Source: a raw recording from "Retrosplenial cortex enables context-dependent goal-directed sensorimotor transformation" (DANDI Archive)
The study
Thirsty head-fixed mice learn to lick for water after a brief whisker deflection, but only while one of two background noises plays. The authors ask how context changes cortical activity between sensation and movement.

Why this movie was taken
One of many sessions combining widefield imaging with a blue laser aimed at one cortical site per trial, to excite inhibitory neurons (VGAT-ChR2, inferred). Awake mouse PB187, left dorsal cortex through the skull, jRGECO1a: brighter means more population calcium; single cells unresolved. One dF/F panel, black -3.0% to white +8.4%, each pixel's 25th percentile subtracted; blood volume and movement uncorrected. Anterior right, lateral up, midline at bottom; top right corner is outside the brain. 27.8 µm pixels, enlarged 2x; 0.1 s per frame (5 averaged). Four 5 s trials are joined, so the picture jumps at 5, 10 and 15 s. Brown noise (whisker unrewarded). Laser (x from left, y from top): 1-2 s control site off left edge, whisker at 1 s, lick ~1.7 s; 6-7 s at 16%, 60%, no stimulus, no lick; 11-12 s at 61%, 46%, whisker at 11 s, no lick; 16-17 s at 38%, 74%, whisker at 16 s, lick ~16.4 s. No water. Any bright spot under the laser is a light artefact. Approximate sites: whisker S1 (36,42), tongue/jaw S1 (61,41), whisker M1/M2 (70,81), retrosplenial (43,90).

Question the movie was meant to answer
Does cortical fluorescence change around whisker deflection, laser or licking, where and when, and does it differ between trials?

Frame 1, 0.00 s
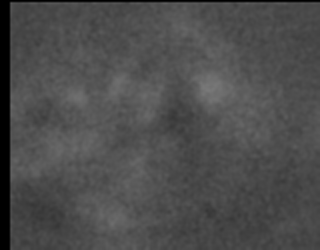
The dorsal cortex of an awake, thirsty mouse is near rest here, one second before the whisker deflection, with only weak, patchy spontaneous activity. Most of the left hemisphere sits close to its own baseline. The strongest patch lies beside the tongue/jaw somatosensory site, with fainter ones near whisker S1 and toward retrosplenial cortex; a slightly quieter zone separates the two sensory regions. Such patchiness is common in awake cortex and may reflect small face or whisker movements, but neither is measured here, and blood volume could contribute.

Each patch pools jRGECO1a calcium signals from many neurons and their processes, so it reports local population activity rather than spikes of single cells. In other work, whisker deflection reaches whisker S1 through brainstem and thalamus within tens of milliseconds, then whisker motor cortex, while licking engages tongue/jaw sensory and motor areas. At 0.1 s per frame, the earliest order of that sequence may be blurred.

Brown noise marks the whisker as unrewarded, so a well-trained mouse should withhold licking. The laser will excite inhibitory neurons, which should silence nearby excitatory cells; this first trial aims it off the imaged cortex, providing a control comparison.

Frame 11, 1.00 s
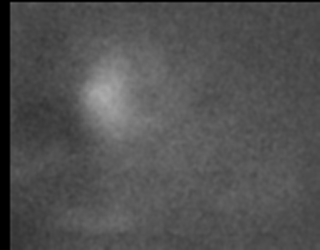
Whisker S1 becomes strongly active before the whisker is deflected, so most of this rise cannot be a response to the stimulus. Cortex first quietens: the patch beside tongue/jaw S1 fades by 0.5 s, when posterior cortex is lowest. A small focus just posterior to the whisker S1 site then appears by 0.7 s and strengthens sharply by 0.8 s, with a second spot anterior and lateral to it and a weak rise across much of the hemisphere.

By 1.0 s the anterior spot has faded and activity forms one patch over whisker S1 that now reaches secondary whisker cortex; both gain about 1% within this 0.1 s. A paired step in primary and secondary whisker cortex is the usual first cortical sign of a deflection (PMC8285666), so this frame probably already contains the start of the evoked response. Jumps this large also occur spontaneously here, so the step alone is not proof. Self-generated whisking or a spontaneous cortical wave probably drove the earlier rise; whisker movement is not shown. Such a fast, focal increase fits calcium better than blood volume.

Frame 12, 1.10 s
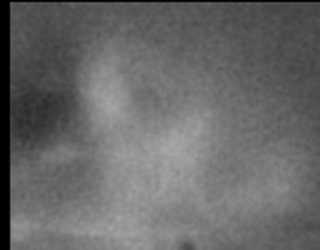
Activity spreads from whisker S1 across much of the dorsal cortex within about 100 ms of the scheduled deflection, while whisker S1 itself hardly grows brighter. Calcium rises by 2-3% medially and anteriorly: in limb and trunk S1, around whisker motor cortex and farther anterior, and along retrosplenial cortex and the midline. The deflection probably triggers this. The same mouse shows the same medial and limb rise at this delay after whisker and tone trials in other sessions, but not after stimulus-free trials. In other work, focal whisker S1 and S2 responses are followed by a widespread rise that includes limb and trunk areas and largely tracks movement (PMC8285666). A startle-like or preparatory body movement is therefore a likely link; whisker S1 projections to motor cortex may add to it.

The tongue/jaw site brightens only modestly, about 0.6 s before the lick. Posterior-lateral cortex, probably visual, falls further below its surroundings. It lies toward the off-brain laser, and in other off-brain trials from this mouse the same posterior edge also dims when the laser comes on, so scattered light probably excites inhibitory cells there, adding to a patch that was already quieter.

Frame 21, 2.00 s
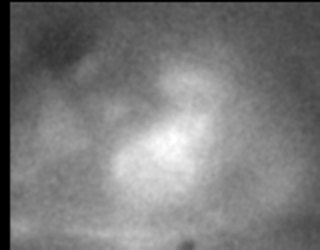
Limb and trunk S1 now dominate the cortex, and their activity builds well before the false-alarm lick, so licking alone cannot explain it. Limb calcium climbs within 0.3 s of the deflection, from about 1% to over 7% by 1.3 s, peaks near 1.6 s, dips by 1.8 s and has almost fully recovered by 2.0 s. An onset this tightly tied to the deflection suggests a stimulus-triggered body movement or arousal response rather than a spontaneous shift; movement is not measured.

Activity around tongue/jaw S1 follows: a separate lateral patch is clear by 1.4 s and peaks near the 1.7 s lick at almost 6%, as does a medial focus that may also include forelimb cortex. The early rise could reflect jaw movement before the detected lick. Frontal cortex is recruited as well: tongue/jaw motor cortex reaches about 4% and anterolateral motor cortex about 3%, forming an arc, while the whisker motor site shows no distinct focus. Whisker S1 no longer stands out by 1.4 s.

Most posterior cortex recovers by 2.0 s, but its lateral corner, toward auditory cortex, stays near or below baseline throughout. Widespread silencing is absent, yet the off-brain laser probably suppresses this nearest cortex.

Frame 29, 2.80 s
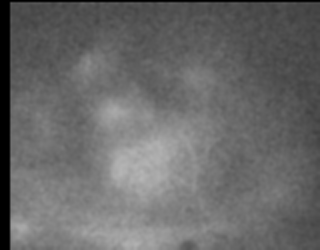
Limb and trunk S1 reach their trial maximum at about 2.2 s, clipping the display, then fall quickly by 2.5 s and more slowly to 2.8 s, probably as movement-related input wanes and jRGECO1a releases calcium. The maximum comes about 0.2 s after the off-brain laser ends, when whisker S1 and medial cortex also brighten, so it belongs to a broad event such as a body movement. The anterior, forelimb-side part fades first, leaving a weaker focus in probable hindlimb or trunk cortex. Activity around tongue/jaw S1 declines more gradually, from about 5% at 2.1 s to about 2.5% by 2.5 s, consistent with licking having stopped, though later licks are not listed.

Whisker S1 becomes active again by 2.2-2.3 s and remains distinct at 2.8 s, with a smaller focus posterior and lateral to it. Renewed whisking is a plausible cause; a second deflection is not scheduled.

Posterior-lateral cortex loses its deep trough within about 0.2 s of laser offset. The same region is released at the same moment in other off-brain trials from this mouse, so scattered light recruiting inhibition is the likelier reading and spontaneous recovery the weaker one. Vessel-like lines emerging as calcium falls suggest blood volume or brain motion contributes to the late signal.

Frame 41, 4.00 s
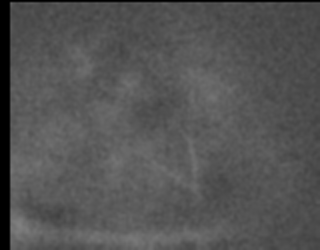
Limb and trunk S1 return close to baseline by 4.0 s, but in steps, which suggests waning bouts of input rather than just slow calcium clearance after one burst. The focus in probable hindlimb or trunk cortex brightens slightly at 3.0 s, then declines; a small posterior part still stands out at 3.6 s before largely collapsing by 3.8 s. Leftover postural movement could drive this, though it is not measured.

Whisker S1 fades from about 3.4 s, while the focus posterior and lateral to it peaks near 3.2 s and lasts until about 3.6-3.8 s. Their different timing suggests partly separate populations; the lateral one may be secondary somatosensory or auditory cortex. Tongue/jaw S1 keeps only a weak, diffuse signal nearby, giving no sign of a second strong licking-related response.

Vessel-like lines and a midline band, perhaps a large vein, outlast the limb focus, strengthening the case for a blood-volume or motion component in the residual signal.

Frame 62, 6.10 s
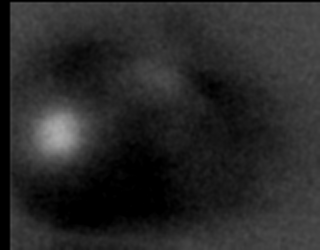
Posterior cortex falls deeply quiet within about 100 ms of the laser's scheduled onset, probably because the light makes inhibitory neurons suppress their excitatory neighbours. The deepest drop spans medial visual or parietal cortex and reaches limb, trunk and retrosplenial cortex, with a shallower one lateral to the laser; more than a third of the hemisphere now lies well below baseline. Activity directly beneath the laser cannot be read, because blue light itself brightens jRGECO1a without calcium (PMC4846379). The off-brain laser produced no such widespread loss, supporting optogenetic inhibition. In other work, silencing spreads further than the light because surrounding cortex loses excitatory input (PMC6892606).

Not all the quiet is laser-driven. Late in the first trial, face S1 just anterior and lateral to whisker S1 reactivates at 4.4-4.6 s, and posterior cortex at 4.9 s. In the new trial, whisker S1 brightens by 5.3 s while lateral and frontal regions dip. By 5.8 s activity is stronger posteriorly, and the trough surrounds tongue/jaw S1, before the laser. This resembles a shifting spontaneous state, which may deepen the suppression. A weak island remains between whisker and tongue/jaw S1.

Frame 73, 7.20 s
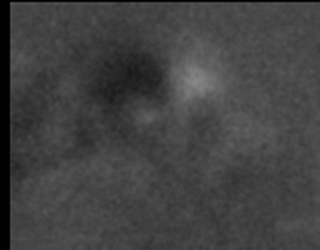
Posterior cortex regains activity within 0.2 s of scheduled laser offset, as expected if light-driven inhibition stops and excitatory neurons resume firing. Limb, trunk and medial posterior cortex had stayed low through nearly the whole second of light, and by 7.0 s the quiet reached whisker S1 and retrosplenial cortex; by 7.2 s most of it is back near baseline. A depression that starts, lasts and ends with the light fits optogenetic inhibition.

The suppression was not uniform, though. An island in face S1 brightened briefly at 6.2-6.3 s. Medial posterior and retrosplenial cortex partly recovered at 6.5 s while the laser should still have been on, and the deepest trough moved forward into limb and whisker S1 by 6.6 s before the posterior trough returned. Ongoing cortical fluctuations probably ride on the inhibition.

Cortex beside tongue/jaw S1 activates near 6.6-6.7 s, fades by 6.8 s, then brightens again by 7.2 s. With no whisker stimulus or lick, small orofacial movement or spontaneous activity could drive it. Cortex just lateral to whisker S1 remains quiet, so recovery is uneven.

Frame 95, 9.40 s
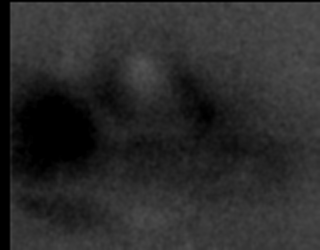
The cortex keeps swinging strongly on its own after the laser, with no stimulus or lick to drive it. Cortex beside tongue/jaw S1 is the most active site first, firing in bouts between 7.4 and 8.5 s without a detected lick, perhaps with small jaw movements. The quiet zone lateral to whisker S1 fills by 7.6 s, and posterior cortex around the laser site is mildly active by 7.9 s, possibly rebound from inhibition. By 8.7 s, face S1 between the whisker and tongue/jaw sites fires strongly, with a band through tongue/jaw motor cortex to anterolateral motor cortex. This pattern fits coupled sensory-motor activity, perhaps from small facial movement. The frontal part fades by 9.4 s, leaving a weak S1 remnant.

Posterior cortex falls quiet from 8.0-8.1 s, partly recovers by 8.7 s and again at 9.2 s, then falls below the display floor by 9.4 s, while tongue/jaw S1 also dips. Its trough lies close to the laser site but begins about 1 s after offset, so direct inhibition cannot explain it; blood volume may contribute, though the rapid swings suggest neural activity. Unlike the quiet during the light, it comes and goes and mostly spares limb and trunk cortex, so low states of this kind can arise without the laser but do not reproduce its full effect.

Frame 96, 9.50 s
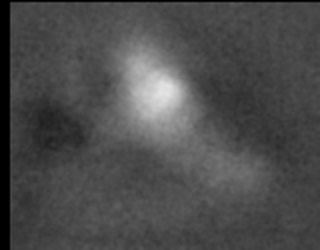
Face S1 between the whisker and tongue/jaw sites fires again, rising within 0.1 s from the weak remnant at 9.4 s to a strong focus, with no stimulus, laser or lick scheduled. Its peak, about 7%, lies anterior and medial to that remnant, with a weaker lateral extension, so neighbouring face or snout territory is probably recruited too. A fainter band runs to anterolateral motor cortex, ending near where it did at 8.7 s. In other work, S1 and motor cortex excite each other; a small facial movement or spontaneous activity could trigger this shared pattern. Both ends appear within the same frame, so the leader is unresolved.

Most of the hemisphere brightens slightly too, and the deep posterior trough shrinks sharply. Recovery this fast argues against blood volume as its main cause and favours a brief neural lull, although brain motion could contribute. The tongue/jaw site itself leaves its dip and rises to just under 2%, probably as the flank of the face focus, while tongue/jaw motor cortex stays near baseline, consistent with no licking.

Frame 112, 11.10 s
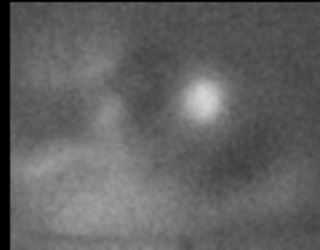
Medial cortex lights up within 0.1 s of the deflection while whisker S1 does not, and face S1 is already falling as the laser starts. Limb, trunk, medial posterior and retrosplenial cortex all brighten at 11.1 s, much as at 1.1 s, so a stimulus-triggered body movement or arousal response is the likely cause; in other sessions this mouse shows it after whisker and tone but not after stimulus-free trials. Whisker S1 was active at 10.8-10.9 s and only declines, so no evoked focus emerges.

Face S1 was broadly active at 10.8 s but has lost most of that by 11.0 s, when the light artefact has barely begun, and is a quiet zone by 11.1 s. Inhibition from the laser over tongue/jaw S1 may deepen it, but spontaneous fluctuation or a stimulus-evoked dip is possible: in a delayed whisker-licking task, deflection briefly suppresses orofacial cortex (PMC8285666). Another trough opens lateral to the whisker motor site, perhaps through lost excitatory input. The artefact hides tongue/jaw S1 itself.

Face S1 and tongue/jaw S1 had also been quiet at 10.3 s. At 10.7 s, with no laser scheduled, posterior cortex briefly fell as low as at 6.1 s, then recovered by 10.8 s.

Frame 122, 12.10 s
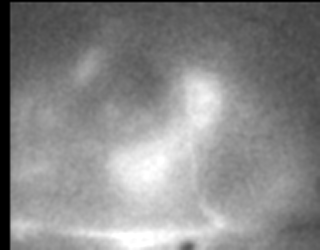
Limb and trunk S1 fire strongly just after the laser is scheduled to stop, much as they did in the first trial, but this time without a lick. They rise with much of medial cortex by 11.3 s, weaken by 11.6-11.8 s, begin recovering at 11.9 s, and surge by 12.1 s. Because recovery starts before laser offset, release from inhibition is not the whole cause; a body movement probably contributes, and the flaring midline and vessel-like lines suggest brain motion or blood volume too.

Face S1 and cortex lateral to the whisker motor site stay quiet through 11.9 s, then partly fill by 12.1 s. This persistence supports inhibition or lost excitatory input more strongly than onset alone did, although the general rise also lifts both troughs. Over tongue/jaw S1, the round artefact becomes an irregular patch, possibly rebound firing mixed with residual light. Whisker S1 develops no distinct evoked focus. Withholding fits the unrewarded context, so silencing need not explain it.

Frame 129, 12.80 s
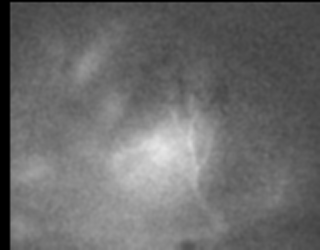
Activity over tongue/jaw S1 outlasts the laser and wanes over several frames, while limb and trunk S1 stay strongly active until about 12.4 s. Tongue/jaw S1 falls from about 7% at 12.1 s to 4% at 12.5 s and near 2.5% by 12.8 s. Blue light itself leaves jRGECO1a transiently brighter (PMC4846379), but in a stimulus-free trial with the laser at this site in another mouse the spot was gone within 0.3 s, so the slower fade here probably includes real firing, from rebound or movement, and slow jRGECO1a decay. Activity in limb and trunk S1 first extends anteriorly, probably into forelimb cortex, peaking near 12.3 s. It then falls by 12.6 s, leaving a smaller focus still near 7% at 12.7 s. Body movement remains a plausible driver.

Face S1 fills briefly to over 2% near 12.2 s, then settles around 1% as a hollow between brighter neighbours, so it is not silent and need not be inhibited. Only a weak patch remains near whisker S1, too late to count as a clear deflection response.

The midline flare collapses between 12.2 and 12.3 s, too fast for blood volume alone and more consistent with brain motion. Vessel-like lines persist as calcium falls, so some residual signal may be non-neural.

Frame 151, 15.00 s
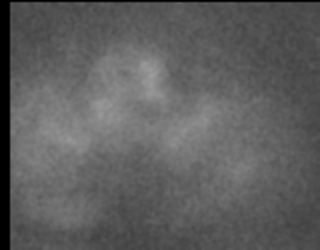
Limb and trunk S1 fire in further bouts rather than simply decaying. They surge again by 13.2-13.3 s, fade through 13.9 s, then leave a compact posterior focus that is bright at 14.3 s and weaker by 14.6 s. The midline flare returns at 13.2 and 14.2-14.3 s and is weaker between them, and flicker outside the brain at 14.0-14.5 s points to movement then, so repeated body movements probably drive both limb input and brain motion. Vessel-like lines persist, so part of the signal is non-neural.

Posterior cortex, probably visual, brightens by 13.3 s and again, strongly, at 14.4-14.5 s, as the lateral focus beyond whisker S1 regains strength. Arousal accompanying movement could explain this; no visual stimulus is described. Face S1 remains a hollow among brighter neighbours but rises to about 2% from 13.8 s, so it is recovering rather than silent.

At 15.0 s the fourth trial begins, so limb quiet here is not decay. Face S1, cortex near whisker S1 and a band just medial to tongue/jaw S1 are mildly active before any stimulus.

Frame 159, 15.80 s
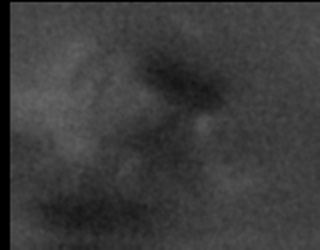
Local quiet spells sweep the cortex before any stimulus or laser, much like the passing low states seen earlier. Face S1 loses its active patch within 0.1 s of 15.0 s; a small trough beside it comes and goes, deepens sharply by 15.7 s, then stretches toward tongue/jaw S1 by 15.8 s. Posterior cortex falls moderately quiet by 15.4-15.5 s, largely recovers by 15.7 s, then drops again more medially, toward retrosplenial cortex. Loss of shared excitatory drive, or spontaneous inhibition, could produce such pauses. Changes this fast fit poorly with blood volume; the quickest falls also strain jRGECO1a's slow decay, so brain motion may contribute.

Cortex around whisker S1 and a band toward tongue/jaw S1 stay active through 15.3-15.4 s, then fade. A compact focus just medial to tongue/jaw S1 peaks near 15.5 s and weakens, perhaps from small jaw or forelimb movement.

These laser-free troughs are patchy and last a few tenths of a second at most. They could account for much of the face S1 dimming at 11.0-11.1 s, but not for the second-long quiet across limb, trunk and posterior cortex at 6.1-7.0 s. With whisker S1 near baseline, an evoked response should be easier to detect than in the first trial.

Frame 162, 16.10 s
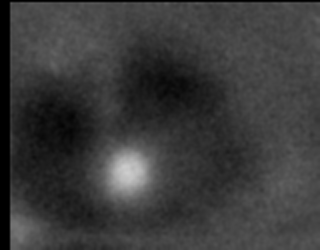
Cortex around the laser site, probably trunk S1 or parietal cortex, falls quiet as the light comes on, but the first silences precede it. Orofacial cortex, centred just behind tongue/jaw S1 and reaching face S1 and tongue/jaw motor cortex, deepens to the display floor by 15.9 s and stays low at 16.0 s, when the light artefact is only faint. By 16.1 s its trough is slightly shallower, so the laser did not start it.

Posterior cortex, probably visual, is near baseline at 15.9 s, then drops sharply at 16.0-16.1 s as quiet spreads medially around the artefact. This timing fits inhibitory neurons suppressing excitatory cells, or reduced shared input, added to an ongoing low state.

Whisker S1 shows no clear evoked focus: a weak patch beside it was already there at 15.9 s and fades by 16.1 s. In other sessions this mouse shows a step in whisker S1 and S2 at this delay, so spreading inhibition may be cancelling or masking the response. The posterior midline edge, probably retrosplenial, brightens slightly, so suppression is not global. Tongue/jaw S1 and anterolateral motor cortex are still below baseline but have begun to climb at 16.1 s, 0.3 s before the lick.

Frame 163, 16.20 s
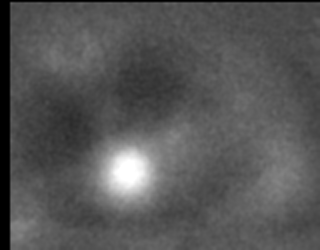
Cortex regains activity across most of the hemisphere while the laser is still scheduled on, about 0.2 s after the deflection and 0.2 s before the lick. The posterior and face S1 troughs both become much shallower, and tongue/jaw S1 climbs from its trough to just above baseline. Inhibition alone therefore does not set their depth. The laser artefact is still bright, so lost light is an unlikely cause. Broad rises also followed the deflections at 1.0 and 11.0 s within 0.1-0.2 s, so a stimulus-triggered movement or arousal signal probably pushes against the low state here too.

Frontal cortex anterior to the whisker motor site, probably anterolateral motor cortex, forms a broad, weak patch. In other work, this area becomes active before licking, so preparation is plausible but unproven. A focus also appears medial to face S1, probably in limb cortex; it lies on one side of the round light spot, so stray light alone does not explain it. Whisker S1 still shows no distinct evoked focus, while the secondary somatosensory or auditory region posterior and lateral to it brightens slightly.

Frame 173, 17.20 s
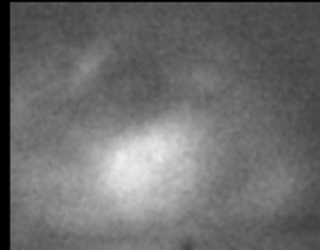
Tongue/jaw S1 and frontal motor cortex activate together around the lick, while cortex behind the laser stays low. By 16.4 s a focus just posterior and lateral to the tongue/jaw site joins an arc through tongue/jaw motor cortex to anterolateral motor cortex; it persists to 16.7 s, then fades. This probably combines motor commands with orofacial feedback. The rise began within 0.2 s of the deflection, as it did in the first trial, so the shorter lead here mainly reflects the earlier lick. Frontal cortex also rose to similar levels in the first trial. The lick occurs despite the laser, though one trial proves little.

Medial posterior cortex falls deeply quiet again by 16.5-16.6 s, so the recovery at 16.2 s was only brief. Its trough shallows by 17.0 s as the artefact dims, fitting waning inhibition.

From 17.1 s limb and trunk S1 surge well beyond the former light spot, and posterior and retrosplenial cortex brighten too. The forelimb side of limb cortex, beside the spot, was already active at 16.2-16.8 s, before and around the lick, so only part of this response was held back. Rebound firing as inhibition lifts, a body movement, or both could drive the surge. Whisker S1 still shows no clear deflection response; a focus posterior and lateral to it strengthens late.

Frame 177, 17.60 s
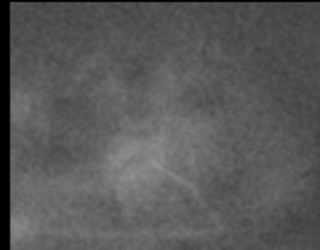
Limb and trunk S1 shut down quickly after their post-laser surge, falling steadily from about 7% at 17.2 s to a patch under 3% by 17.6 s. The decline takes several frames and has no second bout, so it looks like one brief burst ending while jRGECO1a releases its calcium. Part of the fading spot is light artefact, because blue light leaves jRGECO1a transiently brighter (PMC4846379); but the surge reached well past the spot, so it also includes firing. A short rebound as inhibition lifts could explain it. A single body movement could do the same, and limb S1 also peaked 0.2 s after the off-brain laser ended in the first trial, where local rebound is not expected.

The focus posterior and lateral to whisker S1 and the frontal patch anterior to the whisker motor site also fade by 17.6 s, so a shared drop in drive, perhaps as movement ends, probably contributes. Face S1 becomes less distinct from its surroundings as they dim. Posterior cortex keeps weak edge patches, with a darker zone between them and limb cortex.

A vessel-like line and a midline band emerge as calcium falls, again pointing to a non-neural component.

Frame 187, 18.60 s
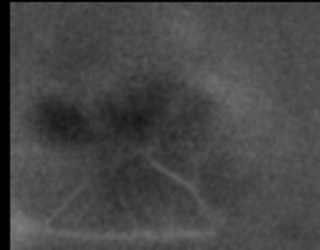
A low state crosses sensory cortex more than a second after the laser should have ended, so neither direct inhibition nor the lick explains it. Posterior cortex, probably visual, falls quiet first by 17.8 s, together with a medial zone toward retrosplenial cortex that soon becomes shallower. Face S1 just anterior and medial to whisker S1 is still active then, and by 18.1 s activity lies closer to whisker S1 itself; whisking could drive this, but it comes too late to be a clear deflection response.

The quiet then reaches the posterior border of whisker S1 by 18.3 s, spreads medially and anteriorly by 18.4 s, and by 18.6 s covers whisker and face S1 toward tongue/jaw S1. Such a stepwise advance suggests loss of shared excitatory drive, perhaps a spontaneous wave. Lateral frontal cortex stays mildly active, so the drop is not global.

Limb and trunk S1 show no second bout, consistent with a single post-laser burst. Sharper vessel-like lines again point to blood volume or motion.

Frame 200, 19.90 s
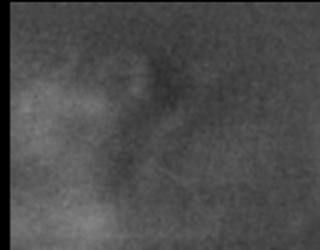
Sensory cortex reverses its balance: posterior cortex, probably visual, goes from quiet to active as the low state moves forward into orofacial cortex. The posterior trough lingers at 19.0 s beside a weakly active medial band. It is gone by 19.2 s, and the area is strongly active by 19.5 s. Over 2 s after the laser, this more likely reflects shifting arousal or a spontaneous wave than rebound.

The anterior edge of tongue/jaw S1 activates briefly at 18.8 s, perhaps with a small jaw movement, and fades by 19.0 s. A trough then opens at this site and by 19.5 s extends from face S1 to lateral frontal cortex. It has mostly filled by 19.7 s, so the pause is short and probably reflects lost shared drive.

At 19.9 s, activity persists posteriorly, including beside whisker S1 and near retrosplenial cortex, while face S1 stays mildly quiet. Vessel-like lines fade gradually, as expected for slow blood-volume recovery, unlike the faster regional swings.

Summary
Sensory input, movement and arousal jointly drive the dorsal cortex; jRGECO1a reports pooled population activity, while the laser should make inhibitory neurons silence nearby excitatory cells.

In the first trial, whisker S1 rose before the deflection (0.7-0.9 s); a further step with secondary whisker cortex at 1.0 s was probably evoked. Activity spread by 1.1 s, limb and trunk S1 exceeded 7% by 1.3 s and peaked at 2.2 s, and tongue/jaw S1 and motor cortex peaked near the false-alarm lick.

With no stimulus or lick, limb, trunk and posterior cortex stayed quiet from 6.1 to 7.0 s and recovered by 7.2 s. Brief, patchier troughs followed without laser, and face S1 and frontal cortex coactivated at 8.7 and 9.5 s.

With the laser on tongue/jaw S1, medial cortex rose at 11.1 s, face S1 dimmed, and limb and trunk S1 surged at 12.1-12.4 s, without a lick.

In the last trial, an orofacial trough preceded the laser and posterior quiet followed it. A tongue/jaw-frontal arc accompanied the lick (16.4-16.7 s), and limb and trunk S1 surged from 17.1 s.

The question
Partly. Fluorescence changes around all three events, and trials differ, but causes are only partly separated.

Only the first deflection comes with a step in whisker S1, on activity already there; none emerges at 11.1 or 16.1-16.2 s. Limb, medial and retrosplenial cortex rise 0.1-0.2 s after the deflection at 1.1 and 11.1 s, with a weaker broad rise at 16.2 s, lick or not. Other sessions of this mouse repeat this after whisker and tone but not after stimulus-free trials, so it is probably stimulus-triggered.

Posterior quiet at 6.1-7.0 s spans the whole laser period and reaches trunk cortex as no laser-free trough does, so inhibition is likely; at 11.1 and 16.1 s it is less certain. The off-brain laser probably inhibits posterior-lateral cortex too (released by 2.2 s, as in other such trials), so it is not a perfect control. Tongue/jaw and frontal activity accompany both licks but begin soon after the deflection.

With one trial per condition and no rewarded noise, context and silencing effects cannot be judged.

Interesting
1. Face S1 and posterior cortex repeatedly enter brief low states without laser (9.4, 10.7, 15.7-15.9 s), and a shallow one moves across sensory cortex at 17.8-18.6 s. This could be lost shared drive as arousal shifts. I am confident the dimming recurs and fairly confident it is neural, since a mouse with a calcium-insensitive marker shows far smaller local swings. Local field potentials and pupil tracking would test it.

2. Limb and trunk S1 peak about 0.2-0.3 s after laser offset in all three deflection trials (2.2, 12.3 and 17.2 s), even with the laser off the brain. That favours body movement over local rebound, though both may add at 12 and 17 s. Confidence is low. Paw and body video, opsin-negative mice and varied laser durations would separate them.

3. Face S1 and anterolateral motor cortex coactivate twice without a scheduled event (8.7 and 9.5 s), suggesting a sensory-motor loop engaged by small facial movements or spontaneously. I am moderately sure of the pairing, unsure of its trigger. Whisker video, faster imaging and silencing either end would test who leads.

